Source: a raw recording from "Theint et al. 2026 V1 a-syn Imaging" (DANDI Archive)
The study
Lewy body dementias involve alpha-synuclein aggregates in cortical neurons and impaired visual perception. Thy1-jRGECO1a mice received alpha-synuclein pre-formed fibrils or a control solution in primary visual cortex (V1) and were imaged awake through a cranial window over the following months.

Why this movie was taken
It is one of many recordings of spontaneous or visually evoked activity, not chosen for what it shows. Mouse 342, head-fixed, 5 months after injection (which injection is not stated), V1 upper layers, 200 µm deep. Left: jRGECO1a fluorescence, a red calcium indicator that brightens when neurons and their processes fire; it does not report aggregates. Right: dF/F of the same field against each pixel's 30th percentile, 0% black to +60% white; faint grain is photon noise. By protocol, gratings in one of 8 directions were shown for 1 s with 3 s of gray between; onsets and directions are not in the file. Clip 0 to 59.6 s, 150 frames, each averaging 4 raw frames (10 Hz), so 0.4 s apart; pixels 1.1 µm. Smoothed and rigidly aligned; motion in depth and bleaching are uncorrected.

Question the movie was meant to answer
Which neurons or processes change in calcium signal during grating viewing, when, and how strongly?

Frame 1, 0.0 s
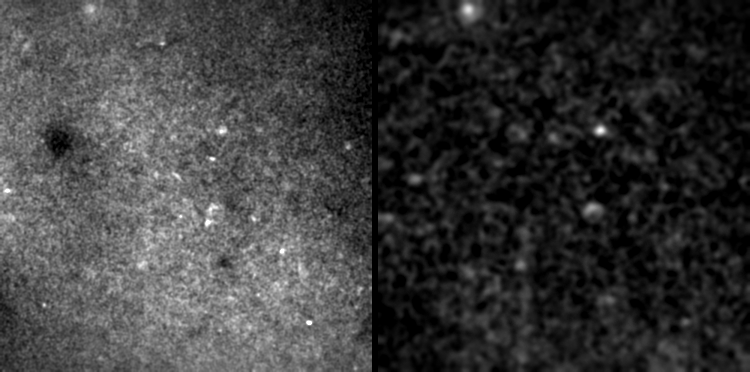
The system is the upper-layer circuit of mouse V1, probably layer 2/3 at this depth. Thy1-driven jRGECO1a sits mainly in excitatory pyramidal neurons, whose dendrites and axons intermingle as neuropil. Spikes open voltage-gated calcium channels, and the indicator brightens within tens of milliseconds, then fades as calcium is cleared. In Thy1-jRGECO1a lines, V1 cells were measured to lose half their signal in only about 0.11 to 0.18 s, under anaesthesia (PMC6181368), so a burst can be nearly gone one frame later. In healthy mouse V1, many of these cells prefer particular grating directions and respond sparsely, so each stimulus should recruit a different small subset. The experiment asks how that recruitment looks months after an injection that may or may not have contained fibrils.

At the start, the network is mostly quiet: the neuropil glows diffusely but dF/F stays near baseline. A few cells or processes are already elevated. A central soma-sized profile shows a brighter rim on one side, as expected if its cytoplasm carries the calcium signal around a dimmer nucleus. A compact spot nearby and another near the field's edge are stronger. Their onsets precede the clip, so grating-driven and spontaneous firing cannot be separated. Several bright raw puncta show little dF/F; these are probably indicator held in lysosomes, which is known in these mice (PMC6181368), or autofluorescent lipofuscin, rather than active neurites. The dark gaps are probably blood vessels, which exclude the indicator.

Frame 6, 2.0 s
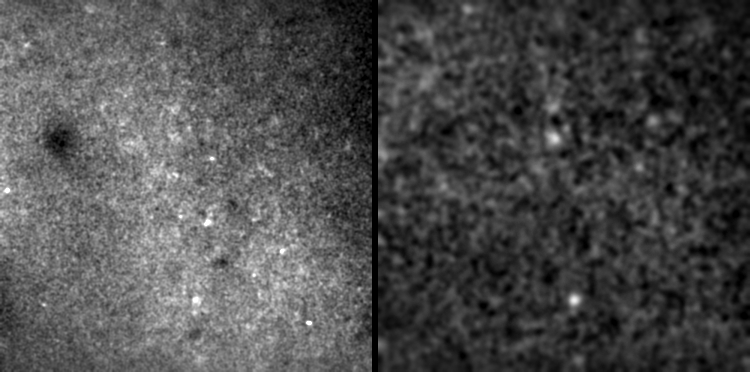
The network fires in brief, scattered bursts, with active sites replacing one another. The central soma-sized profile and the compact spot near it lose most of their signal by 0.4 s, so their firing had probably ended. Other small sites peak at about 0.8 s, the strongest lower right, and mostly fade by 1.2 s; this speed fits short bursts followed by calcium clearance. The cell or process at the upper edge stays elevated to 1.6 s and is nearly at baseline by 2.0 s, suggesting repeated spiking.

Late in the interval, one upper-central site peaks and fades as a close neighbour brightens, and another lights up below. Whether these are separate cells or branches of one cell is unclear. The neuropil also rises diffusely at 2.0 s, possibly from shared input or arousal, though one frame cannot exclude axial motion. The steady raw puncta support the earlier guess of inactive deposits. Without stimulus times, a grating response remains unproven.

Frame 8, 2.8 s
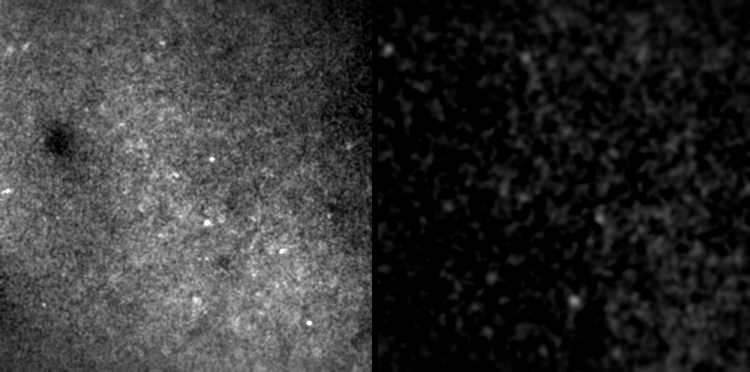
The shared rise ends as fast as it came. The diffuse neuropil signal persists to 2.4 s, then falls by 2.8 s to or below baseline across most of the left side while the lower right stays higher. With a half-decay of 0.11 to 0.18 s, the indicator can follow such a fall once its input stops. The fixed raw puncta and the dark gaps keep their contrast through the drop, so movement in depth is not needed to explain it; an uneven withdrawal of shared input is more likely.

The upper-central site active at 2.0 s is back near background by 2.4 s, as a brief burst would be, while a different site at the upper edge brightens for that one frame. The lower-central site behaves differently: it is strong at 2.0 and 2.4 s and weaker but present at 2.8 s. A single burst would have faded sooner, so this cell or process probably went on spiking for several hundred milliseconds. It shows in the raw fluorescence only while it is active, unlike the fixed puncta.

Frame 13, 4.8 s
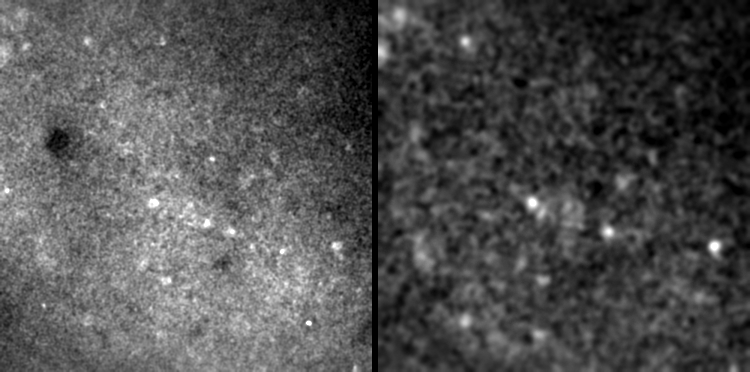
The circuit moves from sparse firing to near-synchronous recruitment. Until 4.4 s, only isolated sites brighten, such as one at the upper right at 3.2 s and one right of centre at 4.0 s, and each fades within a frame, as a short burst would. At 4.8 s, strong compact sites appear together at the centre, near the right edge and at the upper left, while a broader, soma-sized patch beside the central site and much of the neuropil rise more weakly. All were near background at 4.4 s, so calcium entered within about 0.4 s, probably through shared visual or arousal-related input.

The long-standing raw puncta and the dark vessel-like gap persist, so a large focus change is unlikely. This rise follows the one at 2.0 s by only 2.8 s. With gratings starting every 4 s, both cannot be onset responses at the same latency, so at least one is probably internally driven.

The left-side neuropil falls further at 3.2 s, partly recovers at 3.6 s and dips again at 4.0 s. The fixed structures do not change with it, so this is more likely fluctuating shared input than movement in depth.

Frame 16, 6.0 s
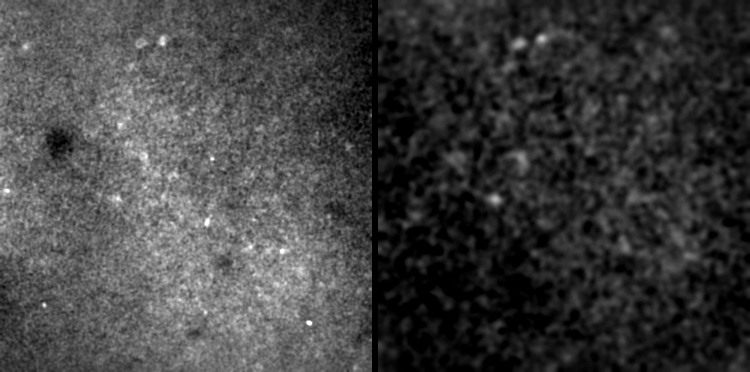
The shared activity of 4.8 s decays in steps while the active sites drop out at different rates. The neuropil loses about a third of its rise by 5.2 s, holds through 5.6 s and is fading by 6.0 s, when the lower left is back near baseline but the upper field is still raised. An intermediate level lasting over half a second outlives the indicator's decay, so input probably continued at a lower rate.

The sites near the right edge and right of centre fall to less than half by 5.2 s, hold weakly at 5.6 s and are near background by 6.0 s. The central site declines more slowly and is gone by 6.0 s. Fast clearance after a burst, followed by sparser spiking, explains both courses, and the fixed puncta stay in view, so the synchronous recruitment at 4.8 s still stands.

A lower-right site is strong only at 5.2 s. Two neighbouring profiles at the upper edge take over: one is active from 5.2 s and strongest at 5.6 s, and the other joins it at 6.0 s. They could be cells or processes firing in turn. No grating response can be assigned.

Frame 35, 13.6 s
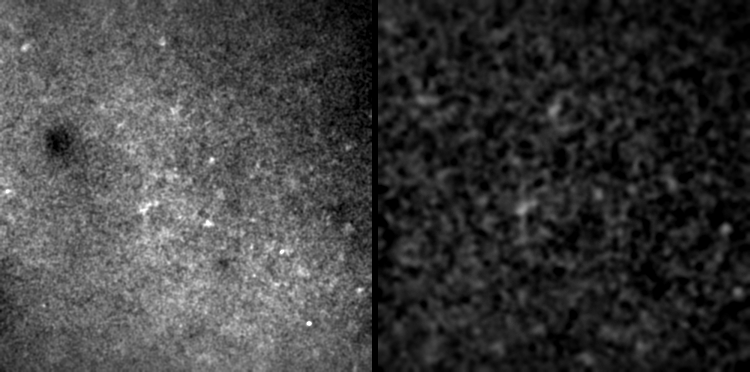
Shared activity empties out, then individual neurons fire strongly and sparsely. By 6.8 s the neuropil is at or below baseline almost everywhere while the fixed puncta keep their brightness, so shared input probably fell. The strongest sites that follow are small rings in the raw fluorescence, as expected of cell bodies with cytoplasmic indicator around dim nuclei, so some compact sites I earlier called possible processes are probably somata.

A right-edge cell fires in two bouts: high from 7.2 to 9.6 s, near background at 10.0 to 10.4 s, then strong again at 11.2 s and fading unevenly until 13.6 s. Both bouts far outlast jRGECO1a decay, so spiking was repeated. A lower-right cell flares at 7.2 s and much more strongly at 12.0 to 12.4 s. A bottom cell is strong at 11.2 s and again at 12.0 s. At 8.8 s at least four central cells brighten within one frame, a small shared event.

At 11.2 s several cells are bright against low neuropil. At 10.0 s the reverse holds: the neuropil rises across the field for a single frame without strong cells, 8 s after the rise at 2.0 s, or two grating cycles. By 13.6 s only weak signals remain, including an elongated central profile.

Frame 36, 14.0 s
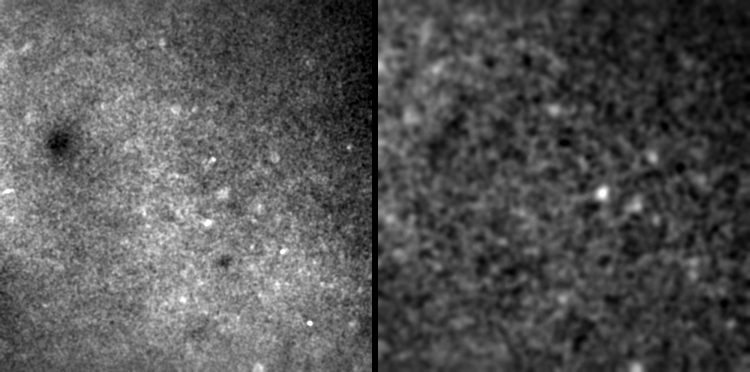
Several neurons brighten as the neuropil rises sharply across the field. A central cell goes from weak to the strongest dF/F signal within 0.4 s, two weaker soma-sized profiles brighten to its right, and a cell at the bottom edge is also up. The central cell outshines its surroundings, which fits spiking-driven calcium entry. The rise across the left and lower neuropil is broader and weaker, as shared input or arousal would produce.

The elongated central profile and an upper-left punctum largely fade from the raw fluorescence while faint rings, probably somata, appear elsewhere. Most puncta persist, so any axial shift is small, but it could account for part of the weaker signals. The elongated profile had been active on and off at the same place for several seconds, so its fading is probably the end of firing.

This rise comes 12 s after the one at 2.0 s and 4 s after the brief one at 10.0 s, matching the grating period. At 6.0 s, the same phase, the neuropil was still raised from the earlier 4.8 s event, which could have hidden a response. Grating locking is therefore possible, though the stimulus times are missing.

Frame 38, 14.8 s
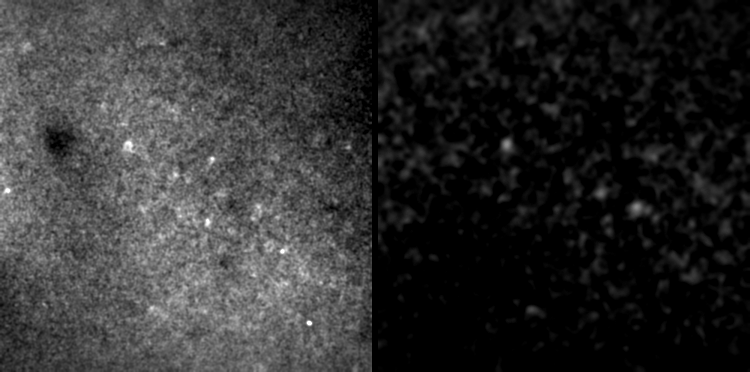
The diffuse rise at 14.0 s subsides while a few neurons stay active against the falling background. The neuropil dims by 14.4 s and sinks to or below baseline by 14.8 s, especially across the left and lower field. That pace matches the fast decay of jRGECO1a in these mice once shared input stops. A new cell beside the large vessel-like gap lights up at 14.4 s and remains elevated at 14.8 s, showing a small bright ring in the raw fluorescence. Its rise opposes the neuropil trend, which fits spiking. The neighbour to the right of the central cell also keeps its signal across all three frames, probably through continued or repeated firing.

The central cell stays strong at 14.4 s and has about half that signal by 14.8 s, and the bottom-edge cell disappears. Calcium clearance explains both. A slight focus shift may have accompanied the rise, but by 14.8 s the fixed structures look as they did before it, so the new cell is unlikely to have simply drifted into view. A strong shared transient lasting under a second is the shape expected of a brief visual response, though it is also the shape of a short arousal or movement event.

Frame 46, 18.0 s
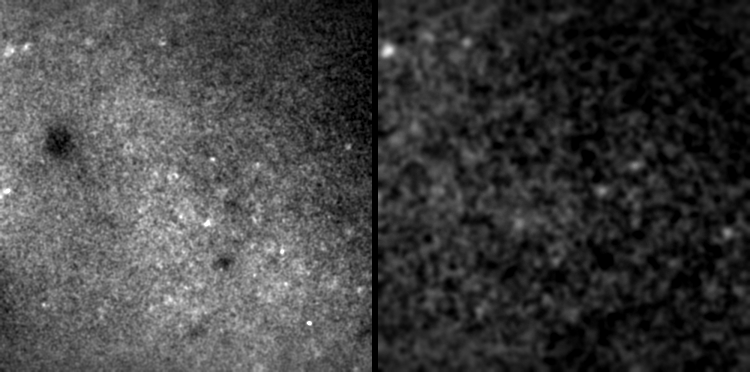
Neurons take turns firing through 16.4 s, then the active set and the shared input fall silent together. A left-central cell lights up strongly at 15.2 s, peaks at 15.6 s, is weaker at 16.0 s and is gone by 16.4 s. That outlasts the decay of a single burst, so it probably spiked over most of a second. Two central neighbours are bright at 16.0 s, one already from 15.6 s. One disappears by 16.4 s while the other weakens, just as a bottom-edge pair and a few weaker sites brighten, so recruitment stays sparse and changing.

By 16.8 s the neuropil sinks to or below baseline almost everywhere and the bottom-edge pair nearly vanishes. The puncta and both gaps keep their contrast, and jRGECO1a here decays fast enough to follow, so a shared pause in input is likelier than a shift in depth.

The neuropil has recovered by 17.6 s without strong cells, then rises modestly at 18.0 s, mainly on the left, as an upper-left-edge site flares. That rise comes 4 s after the one at 14.0 s and 8 s after the one at 10.0 s, so the same phase of the grating cycle has now recurred several times. The neuropil shows no comparable rise in between.

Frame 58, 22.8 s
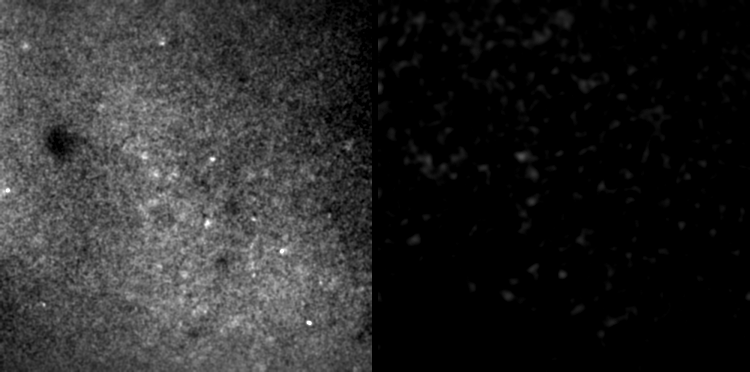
Firing stays sparse, then a broad neuropil rise ends in a field-wide drop. The rise at 18.0 s has faded by 18.8 s. A right-of-centre site, also bright in the raw fluorescence, is strong at 19.6 s, dips at 20.0 s and is moderately active at 20.4 s, as two bursts would be. A separate site just below it is strongest at 21.2 s against quiet neuropil, which suggests local firing, and is gone by 22.0 s. Near the upper-left edge, a site close to the one at 18.0 s brightens at 20.4 s, possibly a neighbour.

At 22.0 s the neuropil rises almost everywhere and one upper-left site stands out; it is already falling at 22.4 s, and by 22.8 s nearly the whole field is at or below baseline. The fixed puncta are fully bright at 22.8 s, so the tissue was in its usual plane and the drop probably reflects shared input ending, perhaps with a brief suppression afterwards.

Rises at 2.0, 10.0, 14.0, 18.0 and 22.0 s share the 4 s grating period, which is good circumstantial evidence for locking to the stimulus, or to movement or arousal that the stimulus triggers. The rise at 4.8 s shows that shared activity also arises off the cycle.

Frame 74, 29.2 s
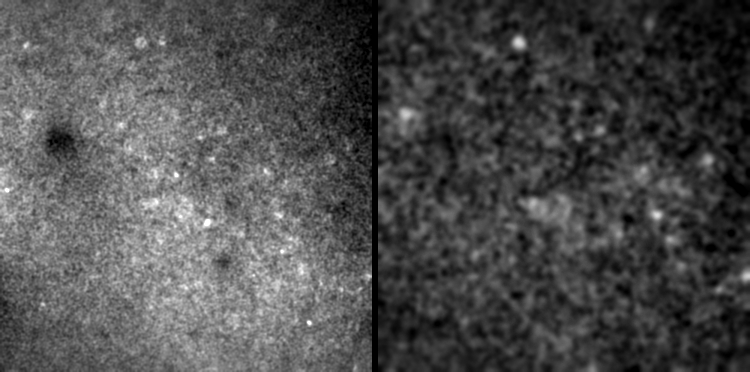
Sparse firing passes between small groups of neurons, and then the neuropil rises across the field. It recovers only to a dim level by 24.0 s, with a few weak lower sites. At 26.0 s it jumps from below baseline across the field, and an upper-central cell and one at the bottom edge stand out strongly against it, which fits local spiking; the upper one is weak by 27.2 s and the bottom one gone.

The upper-edge pair then fires. Both are bright at 27.2 s; the ring-shaped cell is nearly gone at 28.0 s and returns at 29.2 s, while its neighbour peaks at 27.6 s and fades more slowly, so they fire separately.

At 28.0 s a compact site and an elongated patch brighten near the large gap while the right side sinks below baseline, and the fine raw structure differs slightly from usual, so a small axial shift is plausible here. By 29.2 s the patch has faded, but a broader signal remains at the compact site, and a central soma-sized patch and several right-sided cells join a strong neuropil rise. Shared input or arousal is plausible.

The rise at 26.0 s keeps the 4 s phase of the earlier ones. The stronger one at 29.2 s starts 0.8 s too early for it, so it probably has another cause, at least at its start.

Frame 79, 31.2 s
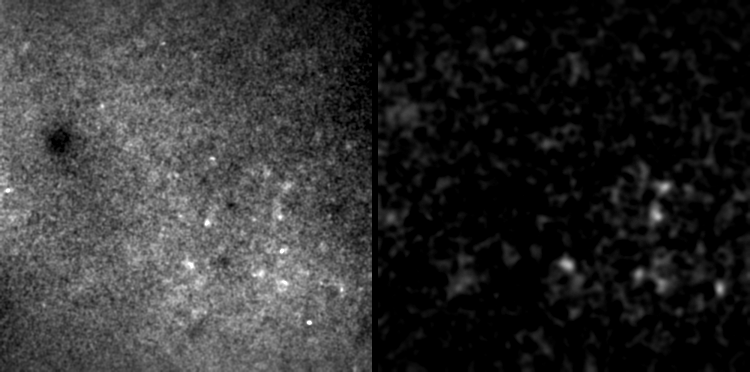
The broad neuropil rise lasts until about 30.0 s and then collapses, leaving a small group of active sites in the lower right half of the field. It dims most in the lower field at 30.4 s, and by 31.2 s most of the field is at or below baseline. Fading shared input explains most of this, but the fine raw structure also differs a little from usual at 30.0 and from 30.8 s on, so a small axial shift may contribute.

A lower-right site flares at 29.6 s, stays strong at 30.0 s and halves by 30.4 s. A left-central and a central site flare at 30.0 s and are much weaker a frame later, as short bursts would be. A beaded diagonal row of raw puncta, perhaps a dendrite or axon, stands out only at 30.0 s, through firing or focus.

The right-of-centre site active at 29.2 s weakens, then returns strongly at 30.8 and 31.2 s, and a lower-central site also spans both frames. Their persistence as the neuropil falls suggests local spiking. A left-edge site is among the strongest at 30.8 s and drops by more than half at 31.2 s. The upper-edge ring cell is weak from 29.6 s and reappears for one frame at 30.8 s, probably with another short burst.

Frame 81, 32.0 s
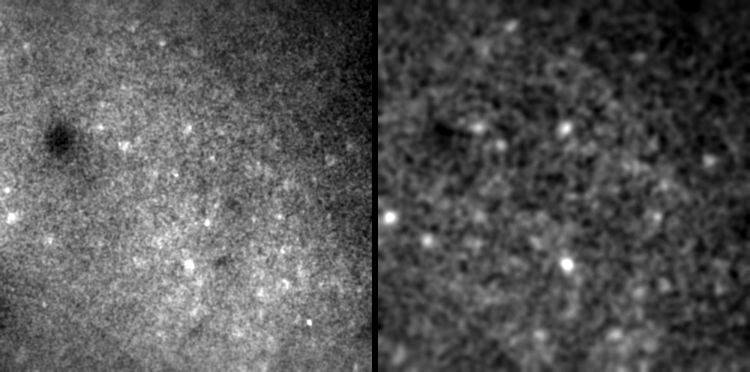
The active set turns over as the neuropil makes its largest rise so far, while one lower-central site keeps firing. That site has stayed about 40% above its surroundings since 30.8 s, climbing only slightly at each step. With jRGECO1a losing half its signal in under 0.2 s, such a plateau over more than a second means sustained spiking, with the shared rise adding to its brightness at 32.0 s. The left-edge site that fired at 30.8 s and dipped at 31.2 s is strong again at 31.6 and 32.0 s, probably in a second bout.

The right-of-centre pair and a lower-right cell with a raw ring, probably a soma, are bright at 31.6 s; by 32.0 s the cell and one of the pair have faded strongly while the other keeps about two thirds of its signal. Sites near the large gap and in the upper centre then appear as the neuropil rises broadly. Shared input is plausible, but some right-sided raw puncta dim and the fine raw structure departs slightly from usual at 31.6 and 32.0 s, so a small axial shift probably contributes to this exchange.

This rise falls half a cycle off the 4 s series, so strong shared activity also occurs without grating timing, through arousal, movement or internal dynamics.

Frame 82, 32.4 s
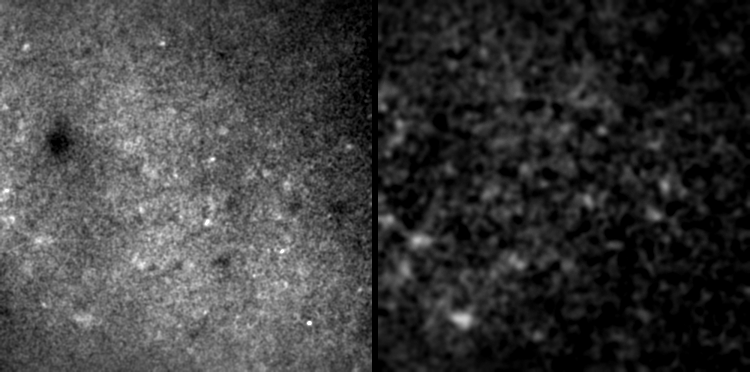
The active set is replaced within one frame as the shared rise ends. The lower-central site, the strongest at 32.0 s, keeps about a third of its signal above the surroundings; the upper-central site weakens similarly, and the left-edge site keeps more than half. jRGECO1a in these mice can lose most of its signal in 0.4 s, so these losses are what ending or slowing of spiking would give, and the sites need not have left focus. The neuropil also drops, most in the lower right. The fixed puncta that had dimmed at 32.0 s are back to their usual contrast, so if the tissue did shift slightly at the peak of the rise, it is now returning to its normal plane.

A new elongated profile appears at the lower left in both raw fluorescence and dF/F, and a compact left-sided site becomes broader. They rise while the neuropil falls, which favours firing of a neurite or soma, although with one frame a small change of plane cannot be excluded.

The sustained spiking I inferred for the lower-central site therefore remains the simplest reading of its plateau.

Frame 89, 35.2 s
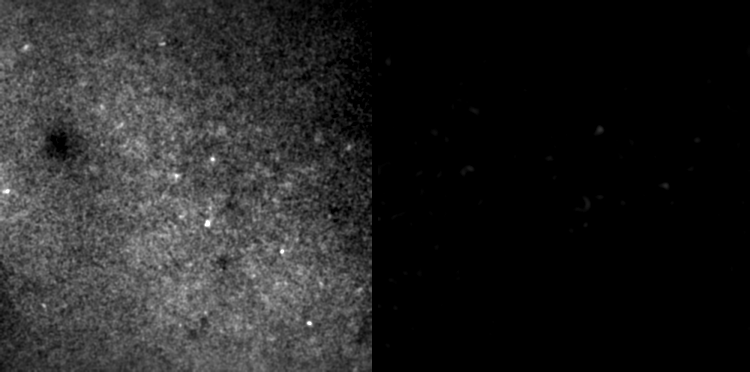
The shared input goes through another fall, recovery and collapse, with one strong brief event near its peak. Most of the field sinks to or below baseline by 32.8 s, while the elongated lower-left profile fades in steps, at about half its signal then and near background by 33.2 s. That course fits a few further spikes and calcium clearance, so it probably did fire rather than drift into the plane. A weaker site left of centre appears at 33.2 s.

The neuropil then recovers by 33.6 s and rises at 34.0 and 34.4 s, when an upper-central profile flares with two weaker neighbours. Its bright, compact form in the raw image far exceeds the diffuse rise, suggesting a burst in a soma or process. By 34.8 s nearly the whole field is below baseline, and it stays there at 35.2 s, the lowest level so far. The fixed puncta and the gap are as sharp as at any time, so this is not a shift in depth. The loss is as fast as jRGECO1a decay allows, and the level below baseline suggests that ongoing activity was briefly suppressed.

The rise at 34.0 s is back on the 4 s phase shared by those at 10.0, 14.0, 18.0, 22.0 and 26.0 s, which strengthens the case for grating-linked input.

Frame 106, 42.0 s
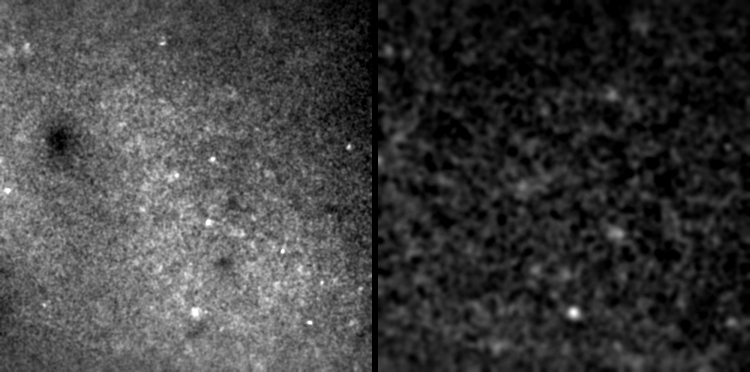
The network climbs out of the deep trough by 36.0 s and returns to sparse firing, with a different small set of neurons or processes active in nearly every view. A left-central site is strong at 36.4 s and gone by 37.6 s. An upper-left-edge cell and a bottom-edge cell follow at 38.4 s, an upper-right profile at 39.6 s, and a second bottom-edge cell at 40.8 s. Each also brightens in the raw fluorescence well above modest neuropil, while the large gap and several puncta persist. Local spiking therefore fits better than a large focus change.

Some sites recur: one beside the large gap is weak at 37.6 s and strong at 40.8 s, and one right of centre is weakly active at 37.6 and 42.0 s.

The neuropil dips sharply at 37.6 s and only returns to its usual level at 38.0 s, so that cycle brings no clear shared rise. By 42.0 s it has risen broadly for one frame's view as a lower-central site flares, again on the phase of the earlier 4 s series. A response that is usually present but sometimes missing is what one would expect of an awake mouse whose state and gaze vary, while rises outside the series show that gratings are not the only source of shared activity.

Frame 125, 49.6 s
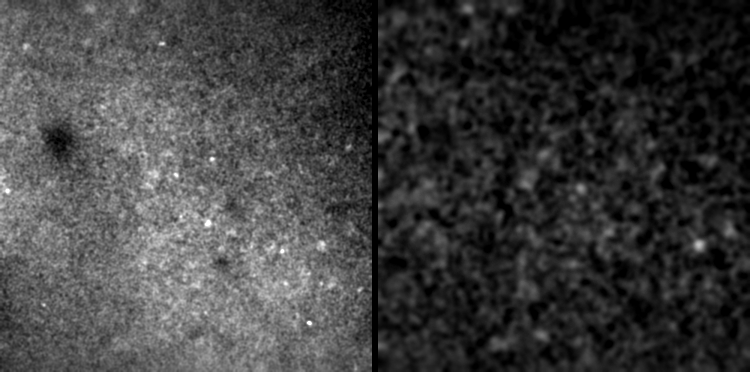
Single neurons fire strongly and in turn while the shared neuropil signal is low, between broad rises at 46.0 and 49.6 s. The lower-central site of 42.0 s fades over 42.4 to 42.8 s and is gone by 43.2 s, when a separate site above it is strongest and weaker sites join near the centre and lower right. A right-of-centre cell dominates at 44.4 and 44.8 s and an upper-central profile at 45.6 s, with little overlap between them.

The neuropil then jumps across the whole field at 46.0 s, the strongest shared rise here, with no cell standing out to match. It is exactly 4 s after the rise at 42.0 s. The next comes at 49.6 s, about one frame early for the series. In healthy mouse V1, neuropil responds to gratings more reliably than single cells do (PMC5519560), which would explain regular shared rises beside irregular cells.

A lower-right cell builds up from 47.6 s and reaches one of the strongest signals at 48.4 and 48.8 s although most neuropil is at or below baseline, so local spiking fits better than field-wide motion. It is still visible at 49.6 s and nearly gone at 50.0 s. Such a two-second course greatly outlasts jRGECO1a decay, so the cell kept spiking, at a falling rate near the end.

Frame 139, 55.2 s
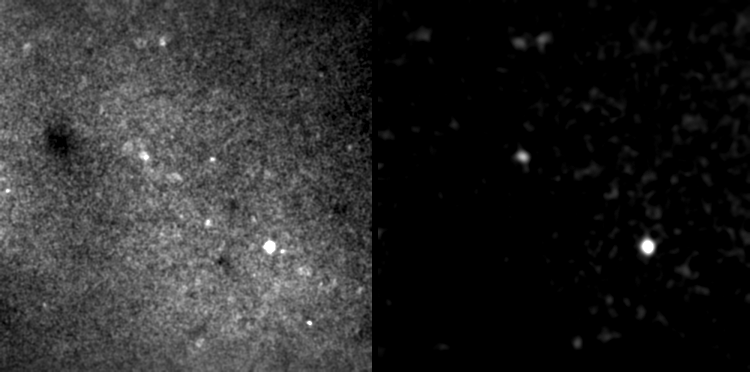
The circuit keeps rotating through small active sets, ending with one neuron firing very strongly just after a shared rise has collapsed. A right-of-centre site brightens at 50.4 s. A diagonal row of three lower-right cells lights up together at 50.8 s and peaks at 51.2 s; their onset within one frame suggests common input. A lower-left cell follows, rising at 51.2 s and strong at 51.6 to 52.0 s as two of the row fade. It and the lowest member of the row are weaker but visible at 52.4 s, so these two fired for over a second. The lower-right cell of 48.4 s is silent at 50.4 s and peaks again at 52.0 s, probably with a second burst. The modest rise in the lower right around 51.2 to 51.6 s accompanies this group rather than the whole field.

At 54.0 s the neuropil rises broadly, and by 54.4 s the rise is mainly in the upper field, with strong upper-left and upper-central sites. It has collapsed by 54.8 s, and by 55.2 s most of the field is below baseline, as fast as jRGECO1a decay permits. The upper-central site outlasts it, brightest at 54.8 s, and at 55.2 s a soma-sized profile at lower right saturates the dF/F scale, from intense spiking.

The 54.0 s rise again falls on the 4 s series.

